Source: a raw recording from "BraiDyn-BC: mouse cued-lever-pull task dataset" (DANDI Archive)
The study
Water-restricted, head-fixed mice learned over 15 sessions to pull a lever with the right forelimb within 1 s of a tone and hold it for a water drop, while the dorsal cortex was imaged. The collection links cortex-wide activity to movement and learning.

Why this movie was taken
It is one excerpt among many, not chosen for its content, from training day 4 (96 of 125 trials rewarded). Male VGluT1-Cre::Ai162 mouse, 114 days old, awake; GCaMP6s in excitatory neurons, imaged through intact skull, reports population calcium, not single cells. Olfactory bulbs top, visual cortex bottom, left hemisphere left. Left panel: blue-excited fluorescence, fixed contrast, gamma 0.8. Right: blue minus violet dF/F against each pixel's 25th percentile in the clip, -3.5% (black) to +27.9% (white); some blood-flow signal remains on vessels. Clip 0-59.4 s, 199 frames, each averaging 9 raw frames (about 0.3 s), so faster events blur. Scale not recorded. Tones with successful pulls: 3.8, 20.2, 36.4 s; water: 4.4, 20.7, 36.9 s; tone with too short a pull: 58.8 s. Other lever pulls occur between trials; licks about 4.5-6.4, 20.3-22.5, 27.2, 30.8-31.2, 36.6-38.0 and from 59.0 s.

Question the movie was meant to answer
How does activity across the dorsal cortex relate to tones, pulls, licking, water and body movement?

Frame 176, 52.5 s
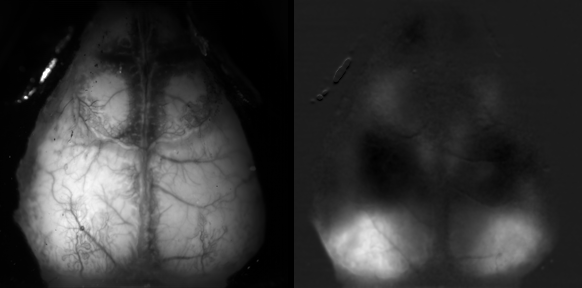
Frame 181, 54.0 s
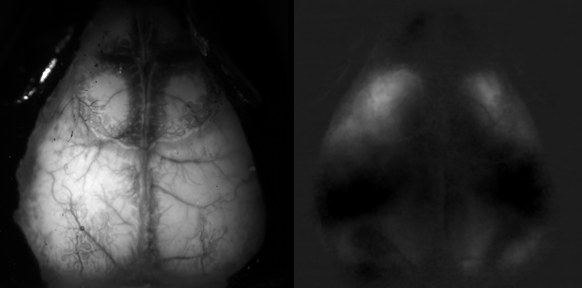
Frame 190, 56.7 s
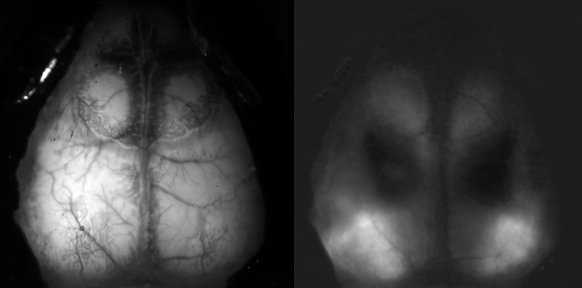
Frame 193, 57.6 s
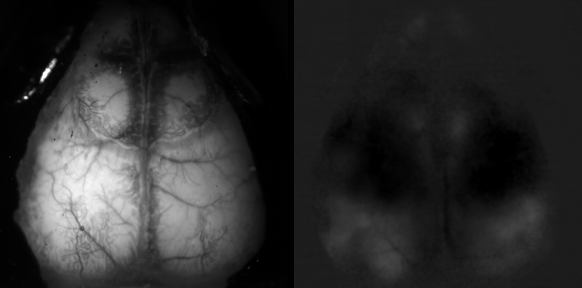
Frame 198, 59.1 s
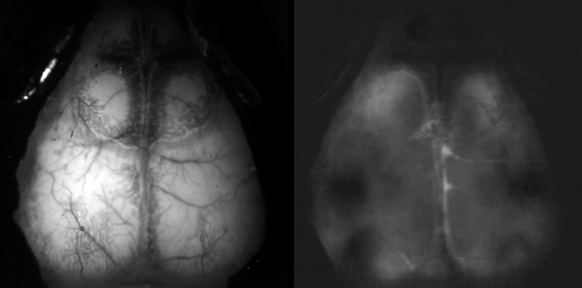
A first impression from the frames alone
Frontal cortex activates alone while somatosensory cortex falls deeply below reference, before an uncued pull. Seen: at 54.0 s both frontal poles and the anterolateral margin are strongly active, more on the left, while a sharply bounded limb-to-whisker territory is among the darkest of the clip. By 54.3 s the frontal signal is easing and the dip remains. The notes list a pull at 54.4 s, limb recovery at 54.6 s and very low load before it. Other sensorimotor bouts raise both areas together. Inference: motor preparation or small orofacial movement with sensory suppression, or a pause in whisking. Delayed blood-volume change may deepen the dip. This is a single event.

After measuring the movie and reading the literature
Frontal cortex flares while body-sensing cortex stays quiet
In a still mouse, the front and front-side cortex lit up on both sides while the body-sensing cortex stayed quiet, and because similar patterns appear in other mice, including one at rest long before any lever pull, this looks more like a known resting fluctuation than preparation for a pull.

What could not be tested comes first. Face, whisker, pupil and EEG signals were not available, so arousal and small mouth movements are inferred.

The mouse sat nearly still before an uncued pull at 54.4 s. Both frontal poles and anterolateral margins brightened to about +8% while limb and barrel somatosensory cortex sat near the display floor. The contrast is real and the strongest in the clip.

Several details change on measurement. The event begins in visual cortex, which flares about a second before the frontal peak. The left bias is largely a display effect of a dim right frontal cortex. The barrel dip is present in blue light (-2.7%), but limb cortex is only slightly below reference in blue (-0.6%); most of its depth comes from a raised violet signal with a blood-volume-like delay. Most barrel pixels are clipped, so true depth is unknown. Similar dips occur without frontal activity.

Is it pull preparation? Mostly not, on this evidence. The same map appears in all five other movies, and blue alone finds 24 events there, so violet subtraction does not create it. More than half come from one resting mouse, in which 12 of 13 events begin at least 8.9 s before its only pull. Of 63 isolated task pulls, only this one is preceded by a sustained match. Against this reading, 9 of 10 task events in the other movies are followed by a pull within 2.5 s, against 6.1 expected (p = 0.031, uncorrected, post hoc; 8 of 10 and p = 0.10 in blue), and one movie has a two-SD pre-pull excess. Mice that are quiet are about to move, which could produce this, but a link to upcoming movement is not excluded.

Events in the other movies fall at lower body load than shifted data (p = 0.024) and at low olfactory bulb signal. The load effect is small, and the bulb follows limb cortex, so it is not independent support. A visual burst comes first in 4 of 5 events in this mouse but only 2 of 19 in others.

The best explanation, at about 65%, is a spontaneous anterolateral frontal fluctuation during quiet immobility. PMC10592480 already describes large, symmetric fluctuations of this region at rest and low arousal, without discernible motor output. The source paper shows pull-aligned averages and does not describe such events in the passages read. What remains undescribed is the visual-first order in one mouse, too few events to claim.

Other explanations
1. Motor preparation for the 54.4 s pull with S1 suppression: about 13%. For: frontal peak 0.4-0.7 s before the pull; in task movies events precede a pull within 2.5 s somewhat more than by chance (9 of 10 vs 6.1, p = 0.031, uncorrected; blue 8 of 10, p = 0.10); 2 SD excess in other3. Against: 62 of 63 isolated pulls lack a sustained match; 12 of 13 rest events are 8.9 s or more from the pull; frontal signal is easing before the pull.
2. Small jaw, tongue or face movement, with or without a pause in whisking: about 15% as the main cause. For: anterolateral map; low barrel and bulb signal suits a whisking or sniffing pause. Against: no lick contact and low load. Needs face video; untested.
3. Haemodynamic or display artefact: under 5% for the whole pattern, since blue alone shows frontal rise, barrel dip and recurrence. Likely for most of the limb depth and the left bias.
4. Relay from a visual burst (eye opening, saccade): possible trigger in this mouse only. Visual activity above its 90th percentile within 1.5 s before onset or at onset: 6 of 24 events overall, of which 4 of 5 in this mouse and 2 of 19 in the other mice. Visual-to-frontal lag correlation in the main movie is 0.15 or less.
5. Brain motion: unlikely (residual shift 0.02 px or less).

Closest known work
NEAREST: PMC10592480 (opened). Same: awake mice, wide-field; anterior lateral frontal cortex fluctuates strongly at rest, symmetric between hemispheres, less synchronised with posterior regions, stronger at low arousal, no discernible sensory input or motor output, hidden by trial averaging. Differs: Thy1-jRGECO1a mice with spontaneous locomotion, correlation states instead of single events; the passages read give no frontal-up/S1-down map and no visual-first order. Left as new: only that ordering and pairing, unproven.
PMC9671502 (opened): activity before self-initiated lever pulls, with body movement decreasing before pulls. Differs: decoding and slow phase, limb S1 most informative; not this map.
PMC8285666 (opened): frontal (ALM) activation with transient deactivation before delayed licking. Differs: cue-triggered, trained, deactivation in orofacial cortex.
PMC5883328 (opened): running-related arousal hyperpolarises barrel cortex; does not explain a dip in stillness.
PMC11136495 (not opened): repertoire of cortical motifs; abstract only.

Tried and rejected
Motion, duplicate-frame and drift checks: none explains it. Blue-only maps to test whether violet subtraction makes the pattern: no for frontal, barrel and recurrence, mostly yes for limb depth. Violet estimates from dim regions were discarded because of display damping. ROI-threshold detection found 0 events in other4, so whole-map correlation was used; it found 1-2 there depending on the mask. General visual-to-frontal lead: 6 of 24 events, not general. Pull relation: none before isolated pulls in most movies, a weak excess within 2.5 s after events. Not runnable: face video, pupil, whisker, EEG, raw violet movie, full sessions.

